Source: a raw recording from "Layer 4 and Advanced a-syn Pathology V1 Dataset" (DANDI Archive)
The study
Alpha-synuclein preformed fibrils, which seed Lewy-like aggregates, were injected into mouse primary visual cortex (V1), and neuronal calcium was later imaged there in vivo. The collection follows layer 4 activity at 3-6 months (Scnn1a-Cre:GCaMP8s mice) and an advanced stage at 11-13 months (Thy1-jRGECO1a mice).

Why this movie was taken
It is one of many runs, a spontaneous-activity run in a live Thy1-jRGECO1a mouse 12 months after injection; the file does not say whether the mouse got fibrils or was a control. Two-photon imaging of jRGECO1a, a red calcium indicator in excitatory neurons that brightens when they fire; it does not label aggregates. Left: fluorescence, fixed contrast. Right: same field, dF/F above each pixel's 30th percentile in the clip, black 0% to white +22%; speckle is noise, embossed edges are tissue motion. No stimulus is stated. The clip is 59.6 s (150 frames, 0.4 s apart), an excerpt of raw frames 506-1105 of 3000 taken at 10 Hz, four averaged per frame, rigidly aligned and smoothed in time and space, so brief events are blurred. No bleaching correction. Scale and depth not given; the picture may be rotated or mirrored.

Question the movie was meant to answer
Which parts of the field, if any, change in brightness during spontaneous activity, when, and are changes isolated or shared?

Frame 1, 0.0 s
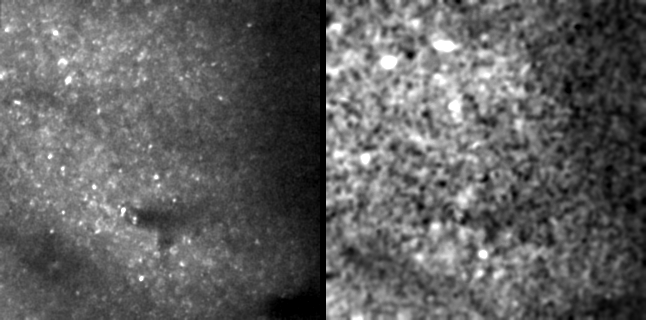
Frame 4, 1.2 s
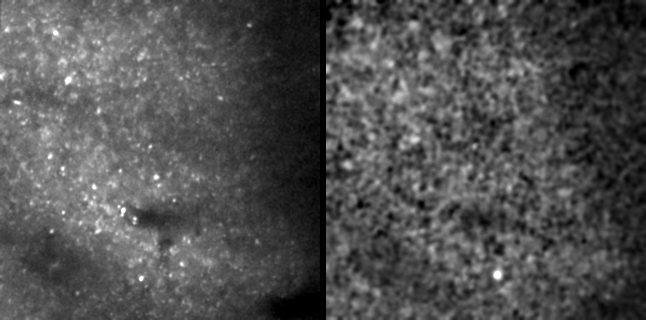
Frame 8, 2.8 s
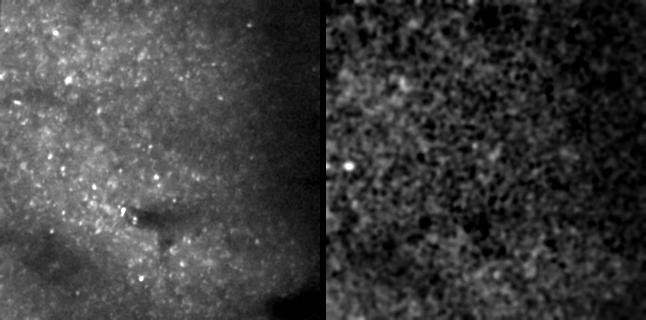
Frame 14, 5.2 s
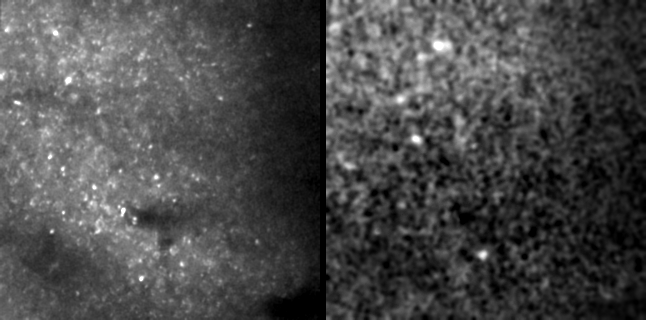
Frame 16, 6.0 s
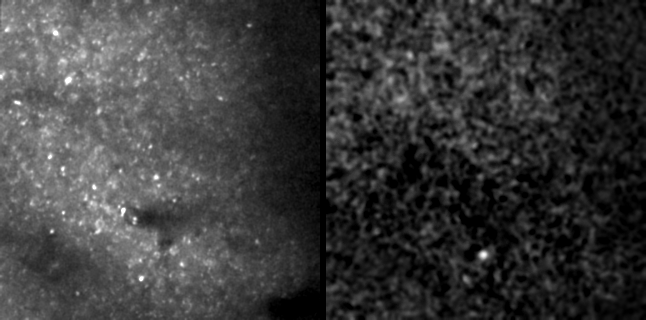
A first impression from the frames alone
Silent cells appear as dark holes in the raised neuropil, sometimes between firing neighbours. Seen: several small dark spots lie where a compact site fires at another time. At 0.0 s a dark spot between the two strongest sites matches the cell that fires at 10.8 and 37.2 s. At 13.6-14.0 s the dark spot beside two firing sites, which the notes treated with caution because of motion, lies at a site active at 18.4 and 38.8 s. At 17.2 s the edge cell is a dark hole in tissue that has brightened. At 26.4-27.2 s a dark streak covers one of the strongest opening cells while its neighbour fires. Inference: these cells do not share the neuropil rise. If so, they are probably in-focus compartments with little neuropil contamination, and a uniform illumination change cannot explain the rise. Inhibition from active neighbours is a more speculative option. The main ordinary explanation is the display: a frequently active site has a raised 30th-percentile baseline and looks dark when silent. Steady puncta would also look dark when tissue brightens.

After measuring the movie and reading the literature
Dark holes are not special to silent cells
At two of four named places an intermittently active site really does look dark in brightened tissue, but it is not below its own resting brightness, active sites do this no more often than other spots, and no dimming by firing neighbours was detected.

Not tested: the cause of any single hole. The raw 3000 frames were unavailable, and axial motion was not measured.

Two of the four named holes are robust. The site at (84,54) is the deepest hole at 0 s, and the edge cell at 17.2-17.6 s; both survive a low baseline. The spot at 13.6-14.0 s is weak against its own noise, and the streak at 26.4-27.2 s is matched by 5-7% of points once the baseline is lowered.

Neither robust site is below rest. The first reads 4% above its 5th percentile when darkest; the edge cell is 1348 raw units against a minimum of 1263. The surround has risen, by 13% and by 7-9%.

Such holes are not special to active sites. Over six movies the lowest site-minus-ring frame falls in the ring's brightest fifth for 26 of 72 active sites, 141 of 380 steady puncta and 185 of 480 random points. In 6 of 6 movies active sites follow the ring at least as steeply as steady puncta, so a general lack of neuropil signal is not supported. For the named cells alone it is not excluded: slopes are 1.17-1.56 but with wide intervals, for the edge cell 0.24-2.38.

What the deepest holes sit on differs between movies. With a low baseline, bright area carries 62-87% of them in three of six movies, but only 13-25% in the other three, where most lie on neither bright nor active area. Active area still holds slightly more than its 5% share in five of six above chance, 7% in this movie. In three movies active sites were more often low when the ring was high, though steady and random points were so in all six.

No dimming by neighbours was detected. This movie leaned that way with 12 sites (z -1.16 and -1.51, p 0.09 and 0.06); adding the two named sites they lacked gave z -0.41. The others gave z -0.48 to 1.67. Inserted dips were detected from 1% in this movie, 1-3% in four others, and not even at 5% in one.

Processing contributes: the p30 display deepens holes, and frame 1, the end of the smoothing window, is noisier. Still, the first site and the edge cell reach their lowest of 150 frames relative to the ring there. Two chosen instants cannot decide whether they were truly excluded.

The nearest opened paper, FISSA, describes apparent negative transients from an active surround. No source paper was found, and injection status is unknown, so nothing here bears on alpha-synuclein.

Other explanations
1. Named sites carry little neuropil signal (about 15%). For: A and edge extremes; edge slope could be as low as 0.24. Against: all four point estimates exceed 1, and active sites as a group are not low in any of 6 movies. Own correlated firing may inflate slopes, so this is not excluded for one cell.
2. Dimming by active neighbours (about 4%). For: in main z -1.16 (p 0.09) in the first version and z -1.51 (p 0.06) with a median ring, in the predicted direction. Against: the 12 sites omitted edge and B; adding them gives z -0.41, p 0.30. Other movies z -0.19 to +1.67 with the median ring, z -0.48 to +1.56 with the mean ring. Inserted dips are detected at p below 0.05 from about 1% in main and other6, 2% in other3 and other5, 3% in other2, and not at 5% in other4. So a small or rare effect remains possible.
3. Motion or defocus (under 10% as main cause). Shift unchanged over frames 1-3 while A goes dark to bright; steady puncta rise with their ring on average. Axial motion was not measured directly. Vessel-edge holes near (125,210) and (135,218) at frames 35, 44, 45 may be lateral shift, not tested separately.
4. Uniform illumination change: disfavoured in main because puncta do not scale with brightness; this does not need the holes.

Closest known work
Nearest opened: PMC5823956 (FISSA; passages opened). It states that neuropil subtraction can give negative signals when neuropil exceeds the somatic signal, and simulates negative transients from an active source nearby. Same: dips relative to surround without a real fall. Differs: subtraction of traces, not a dF/F map. Left as new: nothing beyond a description of this clip.
PMC5519560 (passages opened): V1 neuropil coherent over at least 200 um and more correlated than cells; contamination scale about 0.6. Differs: OGB/GCaMP6s, visual stimuli, no dark holes in the passages read.
PMC6181368 (passages opened): jRGECO1a accumulates in lysosomes and adds background. That these steady puncta are lysosomes is an inference.
PMC8815790 and PMC8643497: found in searches, not opened.

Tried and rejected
The reader's full test on 3000 raw frames with a silent-only baseline could not be run; p5 and p10 of the clip stood in. Could processing have made the holes? Partly: p30 deepens them and makes C look unusual, but A, edge and B at frame 35 survive p5 and sub-pixel re-registration. Frame averaging and 1-2-1 smoothing hide brief events and make neighbouring frames dependent; frame 1 is noisier. Slow decline across the excerpt lowers baselines relative to frame 1; linear detrending leaves A extreme. Left-panel rebuild matches the right panel only at r 0.64-0.81. Ring cleaned of active sites: A and edge stay. In the neighbour test, low values at steady puncta near events in other5 (z -2.57) and far from events in other2 (z -2.71) were unexpected and are unexplained.

